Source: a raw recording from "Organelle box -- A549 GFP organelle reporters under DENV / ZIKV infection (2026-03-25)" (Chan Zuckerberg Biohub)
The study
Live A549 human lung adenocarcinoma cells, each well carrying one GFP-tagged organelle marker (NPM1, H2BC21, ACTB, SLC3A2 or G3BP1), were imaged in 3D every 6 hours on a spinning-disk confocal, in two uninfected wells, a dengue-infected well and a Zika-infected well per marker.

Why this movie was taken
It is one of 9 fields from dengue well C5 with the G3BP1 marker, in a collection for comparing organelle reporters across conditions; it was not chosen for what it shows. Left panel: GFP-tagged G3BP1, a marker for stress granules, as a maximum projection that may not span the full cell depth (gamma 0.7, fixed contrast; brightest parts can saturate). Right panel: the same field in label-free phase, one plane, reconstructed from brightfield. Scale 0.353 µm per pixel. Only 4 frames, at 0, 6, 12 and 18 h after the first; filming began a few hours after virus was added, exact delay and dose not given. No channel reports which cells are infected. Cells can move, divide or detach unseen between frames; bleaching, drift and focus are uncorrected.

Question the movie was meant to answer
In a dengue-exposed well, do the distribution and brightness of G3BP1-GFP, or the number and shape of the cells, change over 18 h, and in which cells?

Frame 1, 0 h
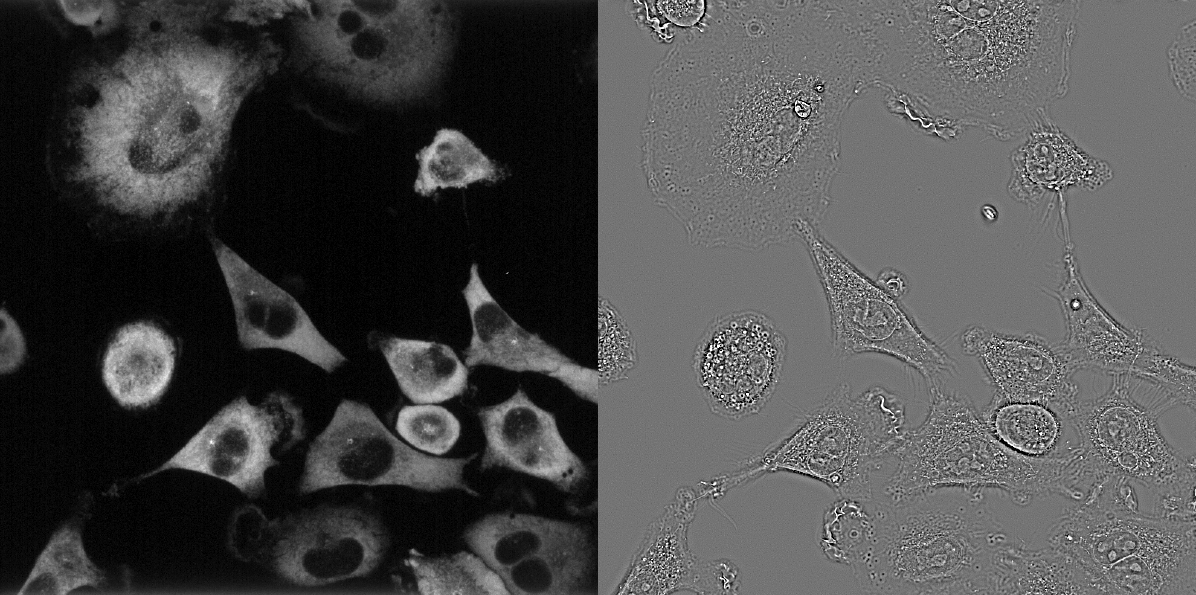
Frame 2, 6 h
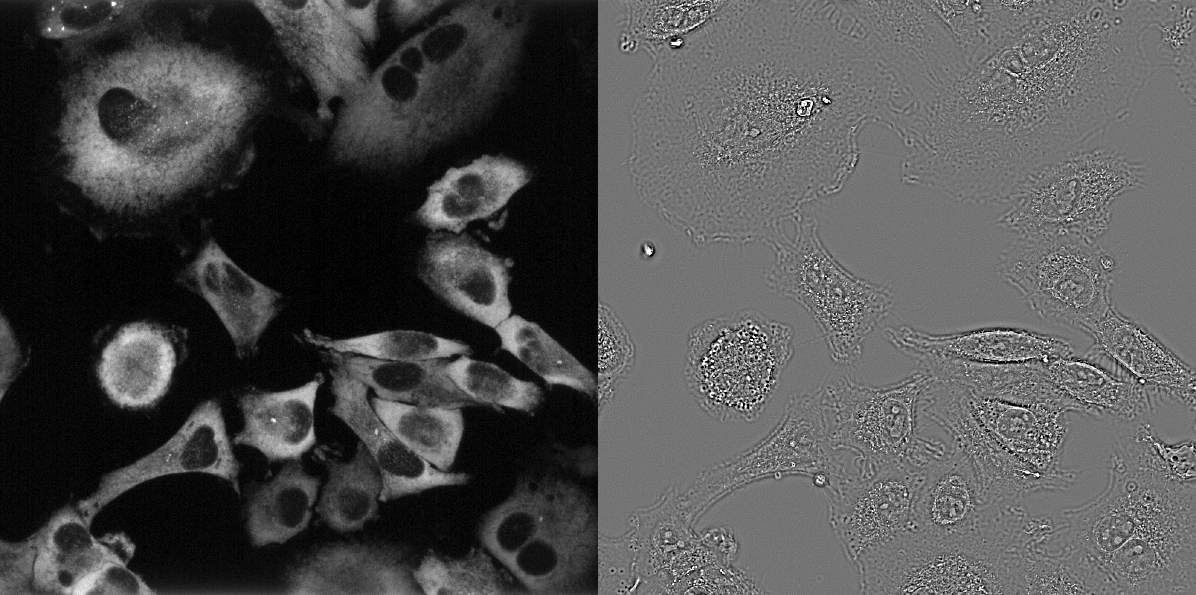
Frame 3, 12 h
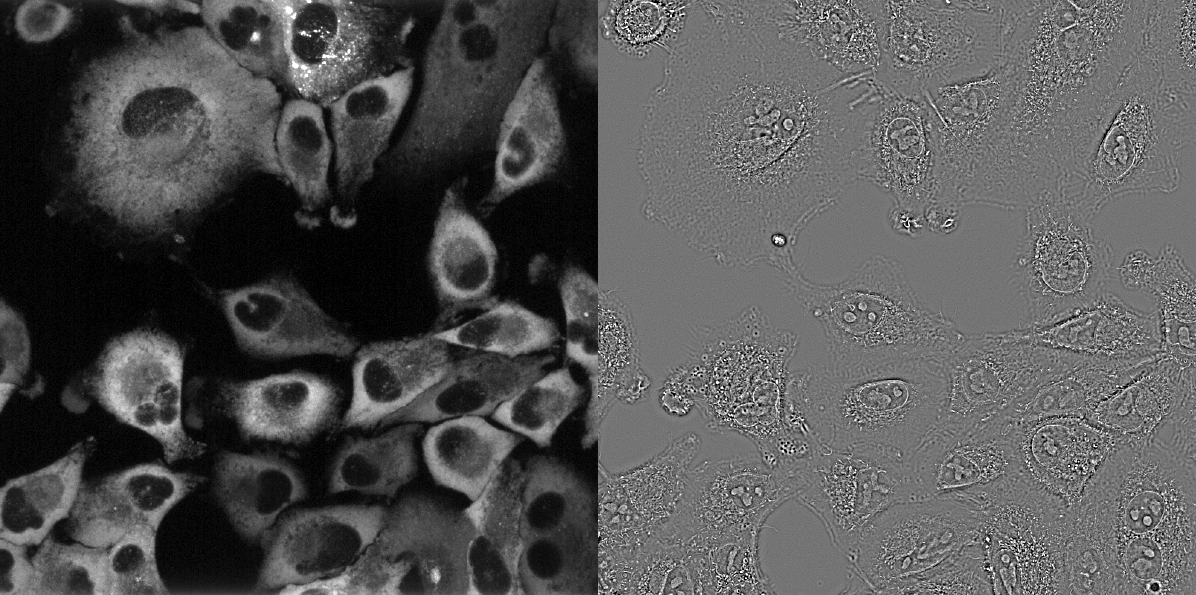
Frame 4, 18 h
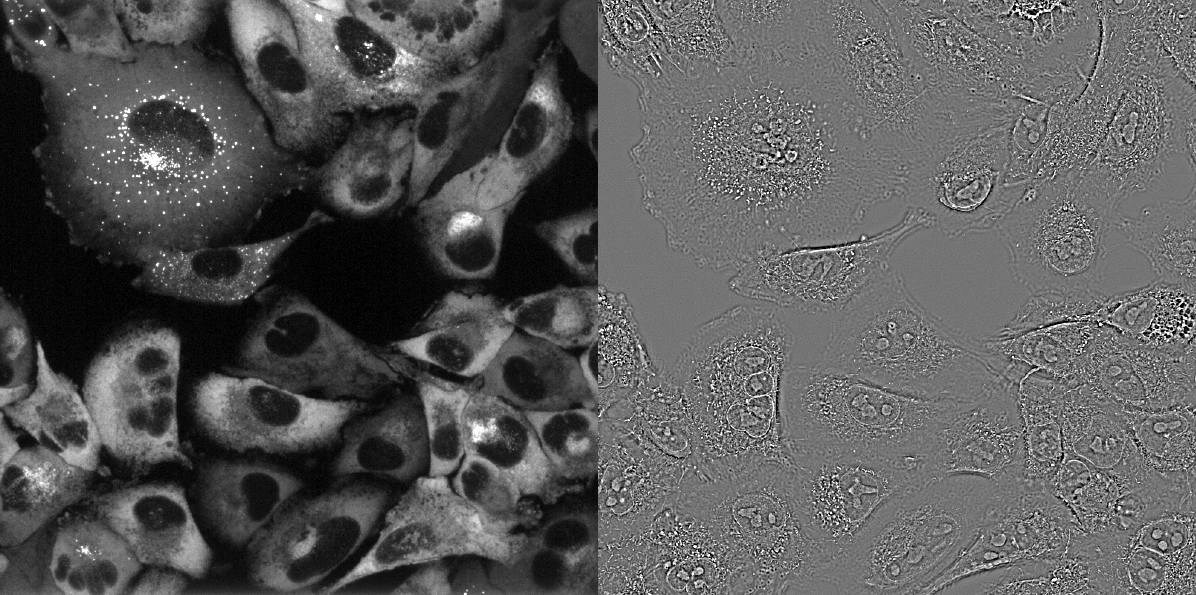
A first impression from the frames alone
A G3BP1-poor zone beside the nucleus may be the site where G3BP1 later accumulates. At 12 h several cells have a smooth, rounded, nucleus-sized zone beside the nucleus where G3BP1 is dimmer than in the surrounding cytoplasm. At 18 h the isolated right-hand cell has its bright cap in the same place relative to the nucleus. A cluster cell near an earlier pale-zone cell also has one, and the densest foci of the broad flat cell lie where its pale zone was. One compartment may first exclude the soluble protein and then recruit it. Candidates are a Golgi/centrosomal region, remodelled ER or a viral replication zone. Pale zones also occur at 0-6 h, so they may be normal organelle territory, with only the filling being new. Identity across 6 h is probable for the isolated and broad cells and uncertain for the cluster cell.

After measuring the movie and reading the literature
Dim zone beside nucleus sometimes later gathers G3BP1
In 4 of 6 hand-picked cells of one dengue-exposed well, a patch beside the nucleus that held less of the protein G3BP1 than nearby cytoplasm at 12 h probably held more at 18 h, but whether the dim patch predicts or causes the later gathering is untested.

G3BP1 normally fills the cytoplasm. The reader proposed that a compartment beside the nucleus first excludes it and then recruits it. The decisive tests, ER, Golgi or viral markers and a comparison of filling with and without an earlier dim zone, could not be run here.

What is seen: the isolated right-hand cell has a smooth dim zone at 12 h (28.5 vs 48.3 in cytoplasm, 4.4 in nucleus). At 18 h the probable same cell has a partly saturated cap on about the same side of the nucleus (124 then 104 degrees). The cap, about 51 µm2, covers only part of a zone of roughly 230 µm2. Of eight hand-picked cells, six were dim at 12 h; four of these brightened, one stayed dim and one is ambiguous. Of two that were not dim, the broad flat cell filled and one did not. The broad cell therefore goes against a required exclusion step, and the cluster cells cannot be traced.

In coded crops, filled zones at 18 h were scored in 13/67 DENV, 1/21 ZIKV and 0/42 uninfected nuclei; without the main field, DENV is 9/48. Clear dim zones at 12 h were 10/60, 6/21 and 1/44, but outside the main field DENV is 4/40, not separable from uninfected. Counting weak zones the rates are 20/60, 8/21 and 11/44. Dim juxtanuclear zones are thus partly ordinary; the filling is the part that separates DENV from the uninfected fields, and even that rests on one well. DENV versus ZIKV is not secure (p=0.17).

An inference, not a test: flaviviruses concentrate ER beside the nucleus in compartments of 50-300 µm2, which could crowd out soluble protein, and G3BP1 colocalises with Zika replication sites and dengue RNA. The rival is that aggregates gather in the usual Golgi/centrosome pocket, unrelated to the earlier dimness. Phase texture was higher in the zone than in cytoplasm in 6 of 8 cells but lower in two.

Projection: a maximum projection of limited depth could make a dim zone where cytoplasm overlies the nucleus. Phase argues against this in the isolated cell, but only the 3D stack could exclude it. It would not make the bright cap. Six-hour gaps leave identity probable, not certain.

Both halves have precedents; the within-cell order was not found in print. Imaging every 10-15 min with an ER marker, then staining the same cells for dsRNA and endogenous G3BP1, would decide.

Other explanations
(a) Two unrelated events in one usual place (about 35%): the juxtanuclear Golgi/centrosome pocket is normally a little dim, and G3BP1 aggregates gather there. For: uninfected cells have weak dim pockets with small bright dots; broad cell and DENV_5 F fill with puncta; broad cell had no dim zone first. Against: in the isolated cell and DENV_5 A, B the fill is a compact patch.
(b) Projection or focus (about 10%): the dim zone is cytoplasm overlying part of the nucleus or thin cytoplasm in a projection that may not span full depth. For: zone and nucleus form one oval at 12 h; the projection limit is stated in the record. Against: phase shows the nuclear outline to one side. It cannot be excluded without the 3D stack, and it could make the dim zone but not the saturated cap.
(c) Mistaken identity over 6 h (about 5% for the isolated cell, higher for DENV_5 A, B, F). Against, isolated cell only: nearest matching cell, moved about 20 px.

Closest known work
Nearest opened: PMC6613768, G3BP1 diffuse in mock Huh7 but strongly colocalised with dsRNA/NS5 replication sites in Zika infection. Differs: fixed cells, Zika, no earlier dim zone described in the passages read.
PMC10754076 (opened): live imaging, flaviviruses concentrate ER in perinuclear main replication compartments of 50-300 µm2, rising from 16 hpi; dengue in its supplement per text. Differs: no G3BP1 in passages returned.
PMC4081823 (opened): G3BP1 colocalises with dengue-2 RNA, including sfRNA puncta, in fixed HuH-7 at 24 h.
PMC9640912 (opened): perinuclear ER signal rises live in dengue infection; no G3BP1.
PMC11962251 (opened review): flaviviruses recruit G3BP1 to replication sites; cites Xia 2015, dengue-induced G3BP1 granules in human lung epithelial cells, not found in the collection.
PMC5533921 (Hou 2017): not openable. PMC12282152: abstract only, an arterivirus recruits G3BP1 to replication sites.
Left as new: the within-cell order, dim first and bright later, in 4 probable live cells.

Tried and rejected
Broad cell as a second clear case: rejected, no dim zone at 12 h. Tracing main cluster and DENV_0 caps back: identity too uncertain. Dengue-specific filling versus Zika: not secure, 13/67 vs 1/21, p=0.17, and a ZIKV cell already has a bright juxtanuclear clump at 12 h. Clear zones as a virus-well feature: weakened, p=0.023 with main but about 0.19 without it (hand calculation). First ROIs partly misplaced, remeasured. Threshold segmentation of the zone leaked, so its area is from an ellipse. The nucleus finder caught gaps between cells (discarded by eye before unmasking) and missed nuclei. Crops were coded but I had seen the whole fields, so masking is imperfect. Cells of one well are not independent replicates; p values are descriptive.

